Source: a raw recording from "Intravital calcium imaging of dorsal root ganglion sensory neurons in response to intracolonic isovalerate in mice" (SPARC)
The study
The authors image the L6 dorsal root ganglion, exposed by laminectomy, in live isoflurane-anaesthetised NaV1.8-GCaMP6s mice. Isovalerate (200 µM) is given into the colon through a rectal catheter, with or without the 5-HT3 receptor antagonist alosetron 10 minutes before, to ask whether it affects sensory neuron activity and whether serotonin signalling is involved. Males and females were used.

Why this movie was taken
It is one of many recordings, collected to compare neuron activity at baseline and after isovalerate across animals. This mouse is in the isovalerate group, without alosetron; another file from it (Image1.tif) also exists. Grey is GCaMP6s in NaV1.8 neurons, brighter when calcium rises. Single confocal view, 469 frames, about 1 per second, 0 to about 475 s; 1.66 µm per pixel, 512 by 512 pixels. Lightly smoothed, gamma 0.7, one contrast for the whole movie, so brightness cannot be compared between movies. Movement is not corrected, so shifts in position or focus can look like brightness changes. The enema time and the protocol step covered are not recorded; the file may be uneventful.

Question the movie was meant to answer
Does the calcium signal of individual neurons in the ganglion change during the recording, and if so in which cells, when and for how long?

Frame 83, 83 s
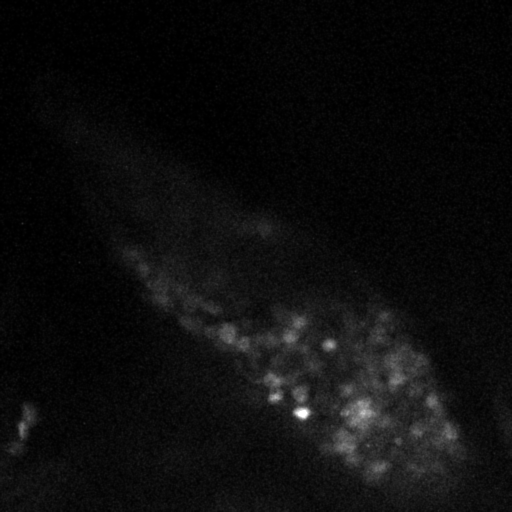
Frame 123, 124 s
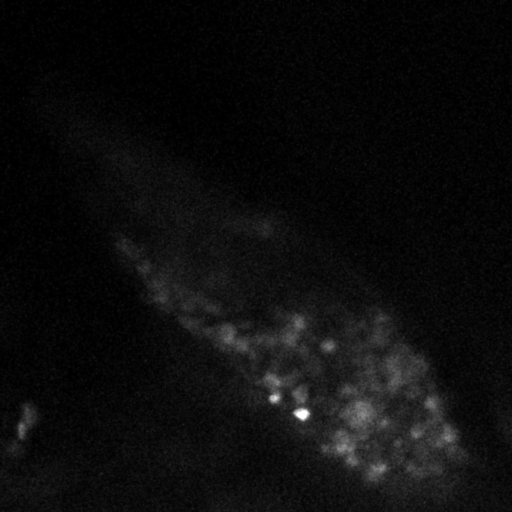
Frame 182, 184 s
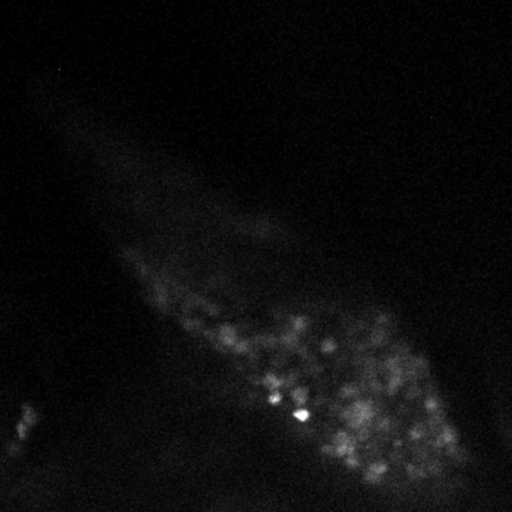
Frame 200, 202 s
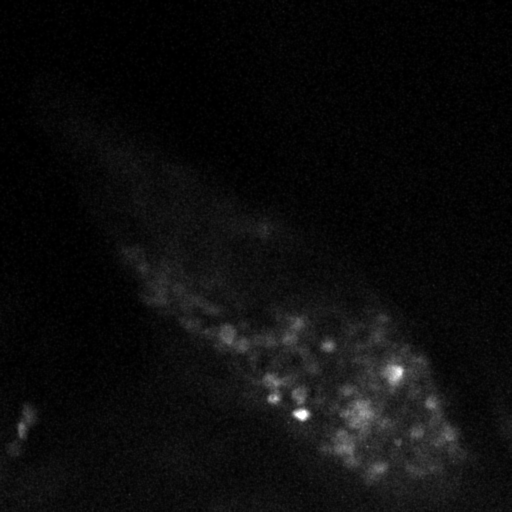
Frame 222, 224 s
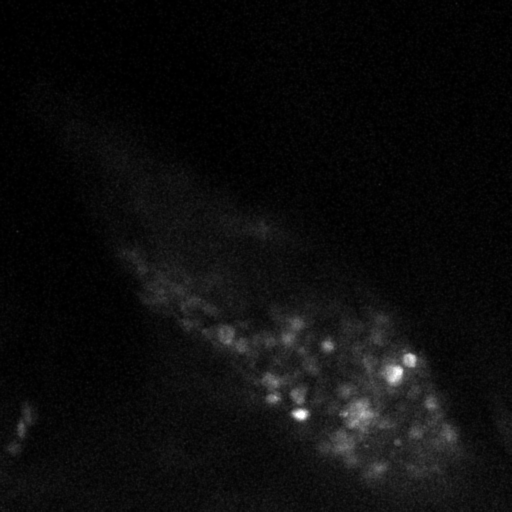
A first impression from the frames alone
Activity recurs about every 124 s: the margin cell starts at 66, 190 and 314 s. The notes' timed onsets for the margin cell are 66, 190 and 314 s, two intervals of about 124 s. The first responder's long episodes start at about 200 and 322 s, a similar gap. The notes call this recurrence but do not point out its regularity. A fourth cycle would be due near 438 s, where only weak, uncertain flickers (443 and 457 s) are recorded and no other cell joins. A timed procedure would give this, such as a repeated infusion or distension step. So would a slow visceral rhythm, since mouse colon is known to generate migrating contractions minutes apart. A rhythm intrinsic to the margin cell is also possible. Three events are few, so chance regularity remains open, and the weak or missing fourth cycle counts against a strict clock.

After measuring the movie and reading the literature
Nerve cells may follow a two-minute experimental schedule
In two separate recordings from one mouse, one sensory nerve cell has bouts that start at almost the same three times after recording began, about two minutes apart, which suggests a timed step of the experiment more than a rhythm of its own, although no log of such a step was available.

The decisive test of cause, onsets against a procedure or pressure log, could not be run: neither is available. What follows about cause is inference, for one mouse.

The reader's timing is right. A neuron at the margin of the L6 ganglion begins bouts at about 66, 191 and 315 s, all three as listed. The first is weak and gradual, and a stricter detector places it five frames later; the others are abrupt. After the second and third, another neuron starts 8-11 s later and stays bright for tens of seconds, and two edge-file cells follow, less regularly.

The same mouse's other file shows this is not a private clock of the cell. There the margin cell starts at frames 65, 188 and 311: 3 of 3 onsets within one frame, which 0.5% of circular shifts achieve, or 4.8% with a looser tolerance. The first responder's two main bouts match within two frames. Of eight pairs of cells that I chose, four align best near zero lag and four do not. Using every detected cell, the two files still align (2.8% of shifts as good; 3.7% without the two main cells), while none of the 14 other movie pairs does. A stricter count gives 10 of 18 onsets matched, at 2.5%.

A free-running rhythm has no reason to know when a file was started, so timed steps by the experimenter are the likeliest cause. Much speaks for caution. Image1 has five further margin onsets, raising the chance of coincidence (12.7% for a random comb). Some cells join at frame 70 in Image1 but not here. The predicted fourth bout is missing. Nothing moves at the three times. No other mouse shares these times. One, given alosetron, has volleys 121 frames apart at frames 174 and 295, with three cells traced in both, but tissue movement was raised then.

Could processing have made this? The movie is a single confocal view, lightly smoothed with one contrast, neither projected nor averaged over time as described. Smoothing and gamma cannot create repeated onset times. Focus drift is slow and alters several other cells; it inflates population counts but not these fast, single-soma bouts. Saturation clips only peaks, not onsets.

The nearest paper opened, PMC6513768, images L6 colorectal somata answering known stimuli ex vivo. What is left is a modest, practical point: likely unrecorded step times near 65, 190 and 312 s in two files from one animal.

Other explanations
1. Slow visceral rhythm (colon or bladder), about 17%. For: minutes-scale motor complexes with rectal nerve bursts are documented ex vivo (PMC7418536), and no pressure record excludes one. Against: phase relative to file start would have to match in two files within about 2 s of a 123 s cycle, about 3% by my estimate. If the second file was itself started at a fixed step, or contractions follow an enema, this merges with the best explanation.
2. Chance, about 5%. For: Image1 has eight margin onsets, so a random 123-frame comb matches all three within 6 frames 12.7% of the time; whole-population p values are only 2.8% and 3.7%. Against: margin, first-responder and population alignments agree.
3. Rhythm intrinsic to the margin cell, about 2%. Against: bouts between the three times, no clear fourth bout, companions recur. Individually rhythmic cells elsewhere have periods of about 28 and 18 frames (330,259 in female 5-7-128; 31,33 in male 7-1-192).
4. Focus, movement or processing artefact, about 1%. Slow focus drift is real and dominates several other cells (303,414; 274,397; 289,339), but the bouts are fast and confined to one soma.

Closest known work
Nearest: PMC6513768 (passages opened), GCaMP6f imaging of colorectal afferent somata in L5-S1 ganglia ex vivo; 90.8% of 791 were in L6, answering 5 s distension steps or luminal flow. Same: L6 somata and colorectal stimuli. Differs: ex vivo and known stimuli. What is left as new is only a start-locked, two-minute repetition in one live mouse, with the stimulus unknown.
PMC7418536 (passages opened): rectal nerve bursts during colonic motor complexes ex vivo; bears on the rhythm rival.
PMC11017743 (abstract passages opened): spontaneous activity in L4 ganglion in vivo; no visceral stimulus, and no such recurrence in the passages read.
PMC13588332 (passages opened): intravital L4/L5 imaging with one timed cold paw stimulus.
Bayrer et al. 2023, Nature: seen only as a citation, not opened.

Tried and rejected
First registration attempt failed on a library argument; replaced by custom cross-correlation.
A loose peak detector flagged slow-drift cells. The stricter onset detector still lists some (303,414; 274,397; 289,339), so the "10 cells at frame 208" in this movie is inflated and is not used as evidence. The 9-6e count of 10 may be inflated too; five cells were traced there and three respond in both volleys.
Movement locked to the three onset times: not found (77th-87th percentile here, 25th-86th in Image1). The movement step at frame 76 falls near the first bout's peak, after its start.
One common schedule across mice: rejected; no other-mouse movie aligns with this one or with Image1, and synchrony was not significant in three of five other movies.
Cells 340,446 and 434,482 do not repeat between files; 412,358 and 188,323 have best lags of 17 and 126. Three pairs lie 9-11 px apart, so their identity is less certain.
Image1 as a copy or simultaneous plane: rejected because of differing events, length and focus.

